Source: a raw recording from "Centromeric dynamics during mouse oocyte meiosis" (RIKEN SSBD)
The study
Confocal time-lapses of mouse oocytes in meiosis, on SUMO, PIAS ligases, Sgo2 and PP2A at centromeres, and on centromeric cohesion.

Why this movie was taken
It is one of several recordings of oocytes in which dominant-negative PIAS is tethered to kinetochores through a Rec8 fragment and CENP-C. Four carry a fragment that is, by its name, non-cleavable (nc), as here; four carry the cleavable version, apparently for comparison. Left panel: fluorescence, green for mNeonGreen-PIAS(dn)-Rec8f(nc)-CENP-C, magenta for H2B-mCherry (chromosomes), a maximum projection of 10 planes 2.6 µm apart, so depth is lost. Right panel: transmitted light, middle plane only. Frames are about 5.58 min apart, from 0 to 803.2 min; the stage at the first frame is not recorded. 0.119 µm per pixel, field about 30 µm. Images are smoothed, gamma 0.8, with fixed contrast per channel, so a weak channel can show mostly background; bleaching is uncorrected. Whole-field jumps are probably re-centring by the microscope; three missing frames are black.
Question the movie was meant to answer (inferred): where is the tethered fusion over time, and how do the chromosomes behave in its presence?

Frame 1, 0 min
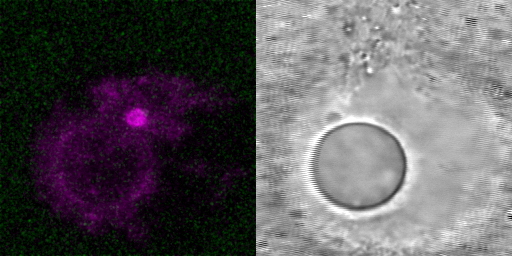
The oocyte is still in prophase I arrest, with its nucleus, the germinal vesicle, apparently intact: transmitted light shows smooth nucleoplasm around one large, sharply bounded nucleolus, with granular cytoplasm beyond. H2B-mCherry marks decondensed chromatin forming a loose, incomplete shell around the nucleolus and spreading into the nucleoplasm. One compact bright body beside it is probably a chromocentre, where pericentromeric heterochromatin of several chromosomes clusters. No individual bivalents are visible.

On resuming meiosis, a mouse oocyte normally breaks down this nucleus, condenses its bivalents and aligns them on a spindle. At anaphase I, separase cleaves Rec8 cohesin along the arms, separating homologues, while Sgo2 and PP2A protect centromeric Rec8 so sister chromatids stay paired until anaphase II.

Here, CENP-C should bring dominant-negative PIAS to kinetochores, probably to disturb SUMO ligation locally. The non-cleavable linker should keep it there after separase acts; a cleavable one should release it, so comparing them could show when PIAS activity matters.

The fusion's signal is mostly background, with at most a faint patch against the bright body, possibly centromeres. Whether it has loaded at centromeres cannot yet be judged, and no meiotic effect can be assessed before resumption.

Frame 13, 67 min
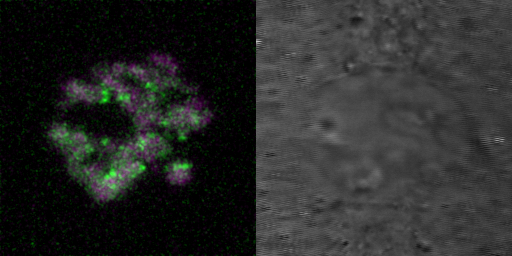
The oocyte has resumed meiosis: germinal vesicle breakdown falls between 33 and 45 min, and the nucleolus goes first. At 33 min it is still sharp and large while chromatin around it becomes patchier; by 39 min it has collapsed to a small remnant, and the chromocentre has lost its compact form, although the outline of the smooth nucleoplasm is still visible. By 45 min that boundary is gone too. CDK1 activation probably drives this, dismantling nucleolus and lamina while condensing chromatin. H2B-mCherry now marks clumped, still crowded chromosomes around an empty region. One separate body is probably a bivalent.

The fusion is still undetectable at 39 min and becomes visible only after breakdown, as sparse faint foci at 45 min, then many brighter ones by 67 min, including a bar or close pair at the edge of the separate body. This fits CENP-C-directed loading at centromeres, though no independent kinetochore marker confirms it. A weaker haze along chromosomes may be chromatin binding by PIAS. Loading may have awaited release of cytoplasmic fusion into the nuclear space or CDK1-dependent kinetochore assembly; ongoing fusion synthesis could also contribute. Early condensation evidently proceeds with the fusion present.

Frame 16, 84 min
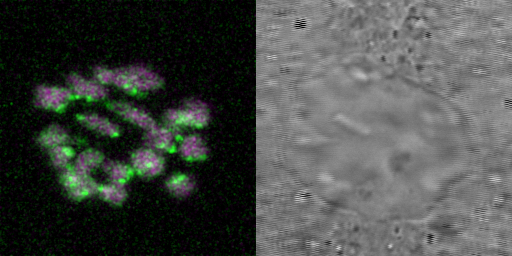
The chromosomes are individualizing into separate bivalents. The crowded H2B-mCherry mass opens progressively from 73 min, and by 84 min about fifteen rods and compact bodies stand apart, some still touching or overlapping in projection (20 bivalents are expected). Continued condensin-driven compaction probably does this, perhaps helped by early microtubules pushing chromosomes apart, which are unlabelled here.

One rod near the centre, also visible as a refractile streak in transmitted light, now carries fusion foci at both ends. Mouse chromosomes are telocentric, so a bivalent joined by a distal chiasma should look like this, which strengthens the case for centromeric loading; a weaker arm haze persists. Many foci on the upper chromosomes face the central space. In other mouse oocytes, kinetochores turn inward around an early microtubule ball, so this may be its start.

The surrounding smooth zone, with a visible edge, is probably former nuclear space that organelles have not entered. The tethered fusion has not prevented bivalent resolution.

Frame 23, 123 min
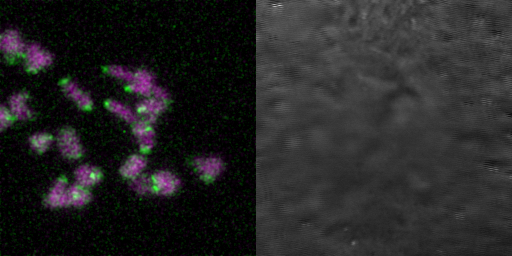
The bivalents are dispersing, and no metaphase plate is forming yet. The H2B-mCherry-marked group loosens progressively from 95 min, spreads beyond one side of the field by 117 min and rearranges noticeably between 117 and 123 min. In other mouse oocytes, growing microtubules and chromosome-arm motors push bivalents onto the surface of an early spindle ball. That is probably happening here, about 80 min after breakdown, although drift and lost depth limit tracking.

Several rods carry fusion foci at both ends and lie roughly parallel around 112-117 min, as expected if homologous kinetochores are beginning to be pulled oppositely. The outlying upper pair still turns its foci inward, which supports the microtubule-ball idea, but no attachment can be shown. The arm haze weakens on many chromosomes while terminal foci persist, so the fusion looks increasingly centromere-restricted; bleaching may contribute.

The former nuclear zone's edge fades, but dimming transmitted light prevents concluding that organelles have entered.

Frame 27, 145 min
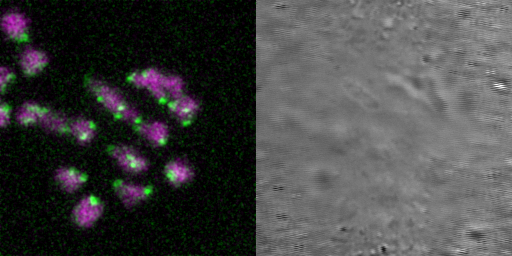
The oocyte remains in early prometaphase, roughly 100-110 min after nuclear breakdown. Its bivalents keep rearranging without gathering on a plate, and by 145 min the lower group has opened into well-separated bodies. Two rods lying end to end from 128 min overlap by 139 min and change again by 145 min, so neighbours are probably sliding past one another, though lost depth could mimic this. Several elongated bodies now share an oblique orientation, perhaps early spindle organisation, but no axis can be assigned without labelled microtubules.

Fusion foci stay discrete through these movements. Some bodies carry them at opposite ends, while outlying ones, at the far upper and lower edges, turn a focus toward the group's centre. This mixture supports a microtubule ball with bivalents on its surface and argues against general biorientation yet.

With transmitted light restored, cytoplasm around the chromosomes still looks smooth and coarser granules lie mainly at its margins, so organelles have probably not filled the former nuclear zone.

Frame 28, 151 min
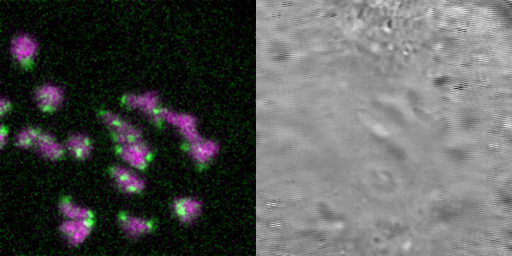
The oocyte remains in prometaphase, with neighbouring bivalents changing partners but not yet converging on a plate. Most chromosomes shift together by a few micrometres. The granular cytoplasm appears to move with them, so this common part is probably drift or re-centring rather than spindle migration.

Relative movement persists beneath it. Two central bivalents that lay end to end now overlap, and a lower pair closes from roughly 4 to 2 µm, while the two outlying upper bodies move apart by about 2 µm. Approach and separation side by side suggest that early microtubules and motors are still sorting chromosomes, although some contacts may be projection overlaps. At the opposite edge, a compact overlapping group opens into an end-to-end chain, which could reflect sliding, tilting or stretching of a bivalent.

Discrete fusion foci survive these rearrangements. The uppermost outlying body keeps its focus toward the group, while others carry foci at opposite ends, so biorientation still looks incomplete.

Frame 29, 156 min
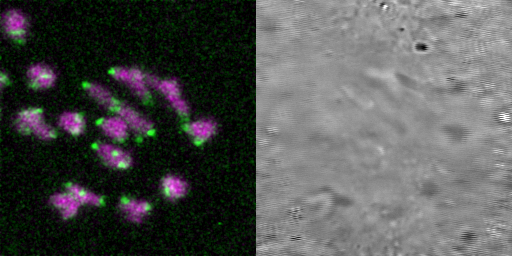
The oocyte remains in prometaphase, but its central bivalents are becoming more parallel, probably as microtubules begin pulling them along an emerging spindle axis. The whole group again shifts by nearly 3 µm, probably mostly drift. Within it, the overlapping central cluster resolves into a compact bivalent beside a thin chain about 10 µm long. The chain's foci at both ends and near the middle suggest two bivalents end to end, although one stretched bivalent remains possible. The neighbouring chain noted at 151 min separates into two oblique, side-by-side rods and a compact body, so it was probably several bivalents rather than one stretched.

Several bright fusion foci now protrude beyond the H2B-mCherry-marked chromatin, mostly along that oblique direction. Poleward kinetochore pulling would do this, though rotation in depth could contribute. The uppermost outlying body still turns its focus inward, so alignment is local and no plate has formed.

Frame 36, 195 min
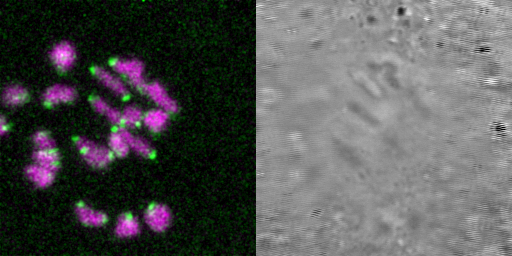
The oocyte is still in prometaphase, about 2.5 h after nuclear breakdown, but local alignment is spreading: by 195 min several bivalents lie parallel, with fusion foci at opposite ends, as expected if homologous kinetochores are pulled along a shared spindle axis. The thin central chain has given way to separate or side-by-side rods, favouring two bivalents over one stretched bivalent.

The group also becomes more compact. The uppermost outlier and lower bodies draw about 4-5 µm closer, while the outlier beside the parallel rods is no longer separate after 167 min; it probably joined them, though it could have left the imaged depth.

A lower body holds both foci toward the group, with its chromatin outward. Motors pushing the arms outward from a microtubule ball would produce this, so biorientation remains incomplete. Chromosomes now partly surround a clear space, perhaps an early prometaphase belt, but no plate has formed. The fusion stays focal; occasional paired foci at one end may be sister kinetochores.

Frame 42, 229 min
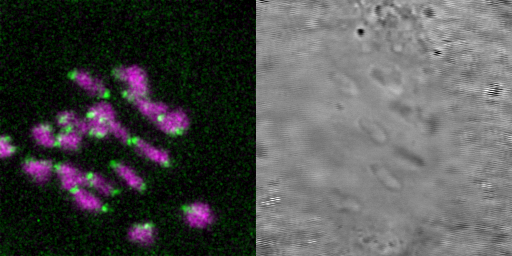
The oocyte has moved further into prometaphase I, just over 3 h after nuclear breakdown, with bivalents biorienting along a shared axis. From 212 min more rods lie parallel, and by 229 min at least five carry fusion foci at opposite ends. Microtubules pulling homologous kinetochores toward opposite poles would probably produce this, so the spindle is likely bipolar, though unlabelled.

Congression is also under way. One lower body separates from its neighbour after 206 min and joins the parallel set with foci at both ends. The uppermost outlier moves about 4 µm inward and probably merges with the cluster by 229 min. These movements fill much of the clear space, and several rods now form a loose, staggered band across the axis, a possible early plate. A 7-8 µm chain resolves into end-to-end bivalents with adjacent foci.

Two lower outliers still turn foci toward the group, so alignment is incomplete. The tethered fusion remains focal and evidently permits biorientation of at least some bivalents.

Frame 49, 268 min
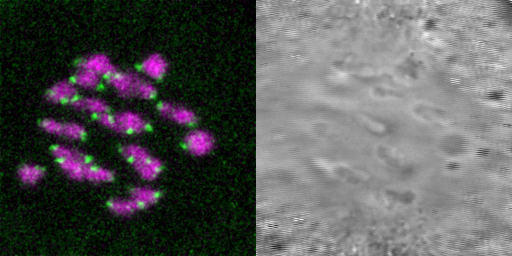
The oocyte is still in prometaphase I, now nearly 4 h after nuclear breakdown, and biorientation is spreading while congression lags. The crowded group at one flank, still tangled at 245 min, opens by 262 min into separate, roughly parallel rods. By 268 min at least six bivalents carry fusion foci at opposite ends, consistent with kinetochores pulled toward the two poles of a probably bipolar, unlabelled spindle. The shared axis also turns by about 10°, perhaps through spindle rotation.

The outliers are being drawn in unevenly. The lowest keeps its foci toward the group until 257 min, then apparently meets a neighbour; by 268 min they form a bar lying across the common axis, so neither is clearly aligned. Another comes to about half its earlier distance from the nearest rod, its focus still facing inward.

The rods remain staggered along the axis, so the possible plate at 229 min has not tightened. Prometaphase this long is normal in mouse oocytes, so the delay cannot be blamed on the fusion.

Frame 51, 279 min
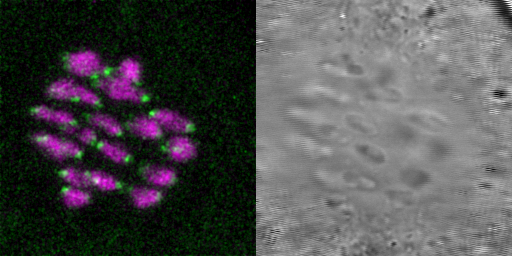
Prometaphase continues, but congression has caught up: the far outliers have been drawn in, so by 279 min all visible bivalents lie in one group about 19 µm across. The lowest outlier on one flank moves roughly 3-4 µm by 273 min, and by 279 min no isolated body remains there, though rapid reshuffling makes its exact identity uncertain. The opposite outlier briefly falls farther from the nearest rod (about 7 µm at 273 min), then returns to within about 3.5 µm, its focus still facing inward. That uneven course suggests intermittent attachment, probably lateral sliding along microtubules, although tilting could contribute.

The bar across the axis opens into two separate bodies at 273 min, so its members were only transiently together. The central overlapping rods also separate, and at least five bivalents show fusion foci at opposite ends. They share one axis but remain spread along it, so biorientation is well advanced without a tight metaphase plate.

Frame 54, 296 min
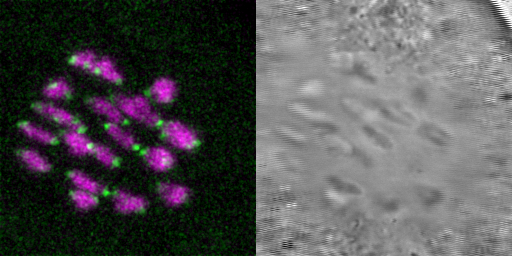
The oocyte is still in prometaphase I, about 4¼ h after nuclear breakdown. Its bivalents become more uniformly parallel while staying scattered along their axis, so biorientation again outpaces congression. The shared axis swings back by roughly 10°, with neighbouring rods turning together; this largely undoes the turn seen by 268 min, so the probable spindle is rocking rather than rotating steadily one way. Sorting continues within it: crowded bivalents on one flank separate into parallel rods, while a central overlapping cluster resolves by 296 min into an end-to-end chain with a bright focus at its junction, probably kinetochores of two neighbours.

At least six rods now carry fusion foci at opposite ends. Central rods measure about 4.3 µm between foci at 290-296 min, against 3.6 µm at 279 min. Stronger poleward tension could stretch them, but identity is uncertain and tilt could contribute.

The compaction at 279 min was partly temporary: one upper body leaves its neighbours after 284 min and becomes isolated, its clearest focus facing inward by 296 min, probably through unstable attachment.

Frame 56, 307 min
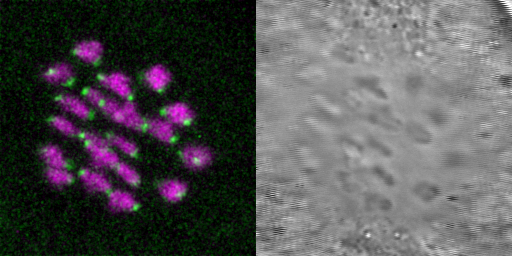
The oocyte remains in prometaphase I, about 4½ h after nuclear breakdown, with established bioriented bivalents beside others still making and losing position. At least seven rods carry fusion foci at opposite ends, yet they stay spread along the axis with no plate.

The upper end-to-end pair separates by 301 min. One member, with foci about 4 µm apart, joins the parallel set while the other is left outermost. On the opposite flank, a bivalent retreats: its inward focus goes from about 1 to 2.5 to 5 µm from the neighbouring rod's end. Because this focus trails, arm-directed pushing outward seems likelier than kinetochore pulling, though tilt could contribute. The isolated upper body shows two foci along the shared axis at 301 min, but only one clearly at 307, perhaps a brief attempt at biorientation.

Central rods are now about 3.8-4.3 µm between foci, so the earlier suggestion of rising tension is weakened. Their axis flattens by 301 min and returns by 307, which fits a spindle that rocks by about 10° without settling.

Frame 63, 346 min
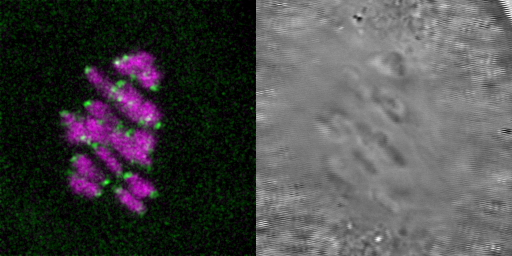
The oocyte moves from late prometaphase I toward metaphase, about 5 h after nuclear breakdown: congression is now catching up with biorientation. Measured along the bivalents' shared axis, the group shortens from about 21 to 15-16 µm while changing little across it. Balanced poleward pulling and arm-directed polar ejection forces probably drive this on a bipolar, unlabelled spindle.

The retreating bivalent stays out at 312 min, meets a rod's end at 318 and merges by 324, so its setback was reversible. The isolated upper body joins neighbours by 312 min, and a bivalent there shows fusion foci at both ends by 335. Another body stands alone on the opposite side at 335 min but returns by 340, so attachments are probably still being corrected.

By 346 min no isolated bodies remain, and the rods form a loose, staggered band with most visible foci toward its two faces. This is an early plate, though crowding in projection hides individual orientations. The focal fusion evidently permits congression.

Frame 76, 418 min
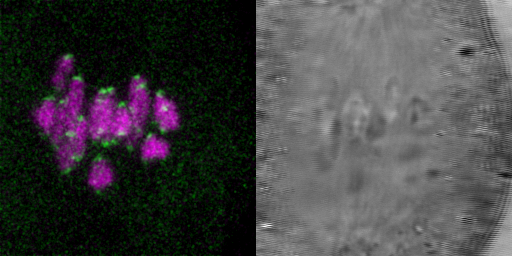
The oocyte remains in late prometaphase I, about 6¼ h after nuclear breakdown, on a spindle that has probably swung round. The bivalents' shared axis turns by roughly 40-45°, mostly between 357 and 396 min, ending nearly parallel to the nearby cortex; rotation of the whole oocyte could contribute. From 379-396 min transmitted light shows fine striations running along this new axis and converging beyond one side of the chromosomes. They are probably microtubule bundles, the first direct support for the spindle inferred until now.

The early plate at 346 min did not hold. One rod detaches by 368 min and others scatter, lengthening the group along its axis to about 20 µm at 379, before it shortens to about 16 µm by 418. Unstable attachments are probably still being corrected.

By 418 min central bivalents form a plate-like block with fusion foci in two rows about 6 µm apart, as opposed homologous kinetochores would give. Three bodies stay off it, two with their clearest focus facing inward. No homologue separation is visible.

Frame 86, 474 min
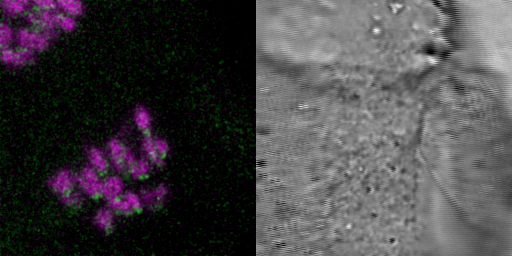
The oocyte goes from metaphase I through anaphase I. From 429 min the off-plate bodies rejoin, and the group shortens along the spindle axis from about 16 to 13 µm. Striations, probably microtubule bundles, run away from both faces, supporting a bipolar spindle. The band stays uneven, and no homologue separation is visible at 463 min.

At 469 min homologues are coming apart. With the cortex unchanged beside them, the chromosomes lengthen along the axis to about 18-19 µm, break up from about 16 resolvable H2B-mCherry bodies to about 27 smaller ones, and concentrate in two layers about 7 µm apart. By 474 min the layers have become two groups roughly 20 µm apart, one partly out of view; the nearer contains a dozen or so bodies smaller than bivalents, its fusion foci mostly facing away from the other group, as kinetochores leading homologues poleward would. Transmitted light now shows a notched boundary between the groups, probably a cleavage furrow. Separase cutting arm Rec8 would explain this, though nothing here reports separase itself.

The fusion therefore neither blocks anaphase I nor leaves centromeres entirely, as expected of a non-cleavable linker. Sister cohesion cannot yet be judged.

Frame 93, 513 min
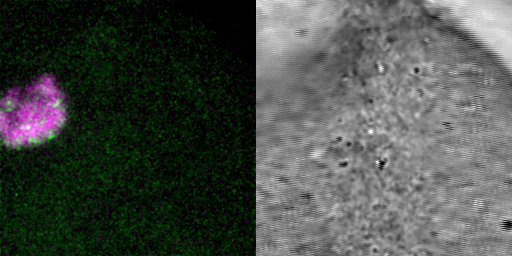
The oocyte completes its first division, as chromosome segregation gives way to telophase I and probably polar body extrusion. At 480 min a sharp, curved boundary lies between the two chromosome groups, with small rounded lobes beyond it, probably the furrow closing around the polar body. The retained chromosomes trail their arms toward it: one rod carries its fusion focus at the far end, as poleward kinetochore pulling predicts.

These chromosomes then clump. Their H2B-mCherry group shrinks from about 14 to 10-11 µm by 485 min, leaves most of the field at 491, and reappears by 502 as a smooth mass about 8-9 µm high with a darker centre. Mouse oocytes normally clump chromosomes like this before meiosis II, without rebuilding a nucleus. The fusion remains in foci, many along the mass's outer face, so its centromeric retention outlasts the presumed separase activity, fitting a non-cleavable linker. Individual chromosomes no longer resolve, so sister cohesion stays unassessable.

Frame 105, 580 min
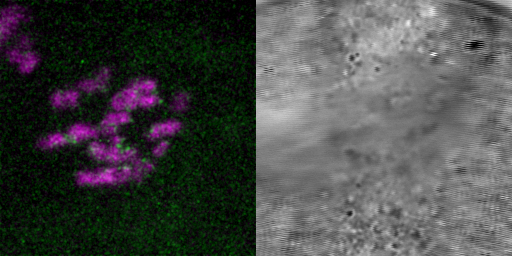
The oocyte has moved into meiosis II prometaphase without an intervening interphase. Its clumped chromosomes stay together to 535 min, with fusion foci concentrated on the face turned away from the first division. The mass then loosens at 547 min, and by 558 min it has opened into an uneven ring about 17 µm across. At 569 min separate, roughly parallel rods appear, and by 580 min they have tilted obliquely. Renewed CDK1 activity and a forming second spindle probably drive this: transmitted light shows smooth, granule-poor cytoplasm around the chromosomes with faint oblique streaks along the rods, though microtubules are unlabelled.

One chain has a focus between two H2B-mCherry bodies, as expected of sister chromatids joined at telocentric centromeres. This hints that centromeric cohesion survives, although touching neighbours would look similar. The fusion looks much dimmer than in the clump, but its foci are only slightly weaker than those on the separating chromosomes at 474 min. They brightened while the chromosomes were packed together and faded as the mass opened, so unclumping accounts for most of the drop and no large loss from centromeres is needed.

A separate group lying beyond the chromosomes may be polar body chromatin, but no boundary is visible.

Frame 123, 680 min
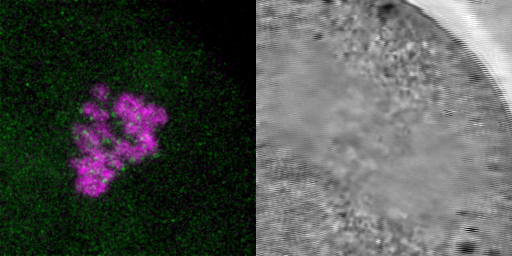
The oocyte builds a meiosis II spindle but does not hold a stable metaphase plate. By 597 min the H2B-mCherry chromosomes gather into a band between two smooth, faintly striated zones, probably the spindle halves, though single bodies already lie about 6 µm outside the group at 591 and 602 min. The band turns by roughly 40° by 614 min, and the spindle axis then lies nearly parallel to the visible cortex, as in normal metaphase II oocytes.

Congression is repeatedly gained and lost. The band is narrowest at 647 and 669 min, about 14-15 µm long and 6-7 µm thick, yet at 647 min strays lie on both sides, the farthest about 7 µm off. At 658 and again at 675-680 min no far outlier remains, but the group is then broader, about 8-9 µm or more along the axis, with a gap inside at 680. Unstable attachments are probably still being corrected. The two smallest strays at 647 min each hold about 2.2-2.4% of all chromosomal H2B-mCherry, close to the 2.5% of an average single chromatid in a set of 20 dyads, and a third, larger one about 4.6%, close to an average dyad. Some sisters may therefore have separated early, although dyads of the smallest chromosomes would measure much the same.

The fusion persists as sparse, dim foci within the band and at its edges, without clear sister pairs. No anaphase II is visible, so centromeric cohesion remains unsettled.

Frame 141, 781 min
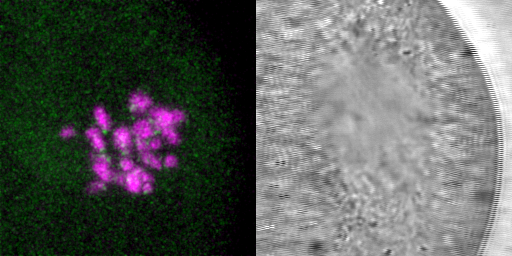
The oocyte stays in meiosis II without a lasting metaphase plate or anaphase II. Its H2B-mCherry chromosomes re-form a band about 14 µm long and 6 µm thick at 714 min, between two smooth spindle-half zones, but small bodies keep straying to either side: two on one side and a fainter one opposite at 697 min, strays on both sides at 720, 736, 747 and 753, and one about 6 µm off at 764. From 770 min the band opens, and by 781 it has become scattered rods.

This persistent straying keeps open the possibility that some sisters have separated prematurely, since single chromatids cannot biorient stably. Most strays hold only about 2-3% of chromosomal H2B-mCherry, nearer an average chromatid than a dyad, although small dyads with faulty attachments would look similar. Some cohesion may survive: a stray pair at 742-747 min, together holding about a dyad's worth of H2B at 747, has a fusion focus between its bodies, as joined telocentric sisters would, and so do rods lying end to end at 781. The pair is not decisive, because two strays lay about 7 µm apart on that side at 736 min and may simply have met. At 753 min the two bodies, still about 3 µm apart, have no clear focus between them and form a string with a third; by 759 min that side is clear, so strays are recaptured within minutes.

The two smooth zones also merge into one by 781 min, so spindle tilt may exaggerate the final scatter. Sparse, dim fusion foci persist, indicating that some tethered PIAS remains.

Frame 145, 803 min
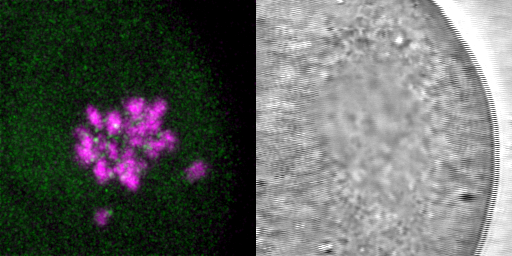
At the end of the recording, about 12½ h after nuclear breakdown, the oocyte is still in meiosis II, losing and recapturing chromosomes without entering anaphase II. The stray at one flank rejoins by 786 min, while a body on the opposite flank leaves the group by 792 and then stays about 3 µm from the nearest chromosomes. A smaller neighbour apparently returns by 803. Another body, probably one at the group's edge at 792, lies about 3.5 µm away by 798 and carries a single fusion focus at one end. It holds only about 2.3% of chromosomal H2B-mCherry, against 3.6-3.8% in the flanking body. A prematurely separated telocentric chromatid would look like this, though a small dyad with merged sister foci would too.

The main group rounds up to about 12 by 11 µm, with several rods pointing outward and foci mostly inside. This suggests a plate turned partly face-on, so the scatter noted at 781 min was probably partly spindle tilt.

Unfertilized mouse oocytes normally arrest at metaphase II, so absent anaphase cannot be blamed on the fusion. The continuing loss of chromosomes from the plate is less expected, because normal mouse eggs form stable kinetochore attachments by the end of prometaphase II and keep them (PMC6680117). Faint foci persist, but centromeric cohesion remains unresolved.

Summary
The oocyte leaves prophase I arrest, divides once and enters meiosis II. Its nucleus breaks down at 33-45 min, nucleolus first, probably through CDK1 activation, and its chromatin resolves into separate bivalents by 84 min. The fusion appears from 45 min as foci, mostly at bivalent ends, where telocentric centromeres lie. Bivalents scatter, probably around a microtubule ball, then biorient: by 279 min many lie parallel with foci at opposite ends. Congression lags; an early plate at 346 min loosens by 379, while the spindle axis probably turns. Homologues separate at 469 min, and by 474 two chromosome groups lie about 20 µm apart beside a probable furrow, so separase has probably cut arm Rec8. Retained chromosomes clump by 502 min and reopen by 558 without an interphase. A meiosis II band forms at 597 min, but small bodies keep straying until 803 min. No anaphase II occurs, as expected of an unfertilized oocyte.

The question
The movie answers this partly. Location is fairly clear: the fusion occupies discrete, apparently centromeric foci from 45 min (151 and 279 min), persists after anaphase I (474 min) and remains as faint foci at 803 min. That fits a non-cleavable linker, although no independent kinetochore marker confirms it. Two oocytes with the cleavable fusion give a mixed comparison: foci fall almost to background after anaphase I in one, where the chromosomes followed may be those of the polar body, and less clearly in the other. The chromosomes condense, biorient, segregate and enter meiosis II, so the fusion blocks none of these steps. They align unstably in both divisions. Whether tethered PIAS causes this, or weakens centromeric cohesion, is not answered: sisters are not resolved, and more cleavable oocytes and an untethered control are needed.

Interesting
1. The fusion's foci fade to about half before homologues separate, from 151 to 463 min, then hold roughly steady through meiosis II apart from a brightening while the chromosomes are clumped. Non-cleavable and cleavable oocytes both fade like this before anaphase, so separase is not the cause; bleaching, depth or centromere turnover could be. The haze around the chromosomes roughly doubles between 580 and 803 min, which may be new fusion or autofluorescence. Photobleaching recovery and intensity ratios to a kinetochore marker would separate these.

2. Bivalents biorient well before they hold a plate, and the plate at 346 min loosens as their axis turns 40-45°. Attachments may be unstable, or spindle rotation may disturb alignment. The loosening is fairly certain, its cause is not. Labelled microtubules and cold-stable attachment assays, with controls, would separate these.

3. Single bodies lie off the meiosis II group in about four of every five frames from 608 min, and a second non-cleavable oocyte does the same. A third shows few, but its plate is seen nearly face-on. The one cleavable oocyte whose egg chromosomes can be followed late holds a tight band with no strays. Most strays here hold about 2-3% of the H2B-mCherry signal, near the 2.5% of an average chromatid, so some sisters may have separated early; experimental REC8 loss frees and scatters chromatids in mouse eggs (PMC12618256). Confidence is low, since small dyads would measure alike and very few oocytes were compared. Chromosome spreads with kinetochore counts would decide.

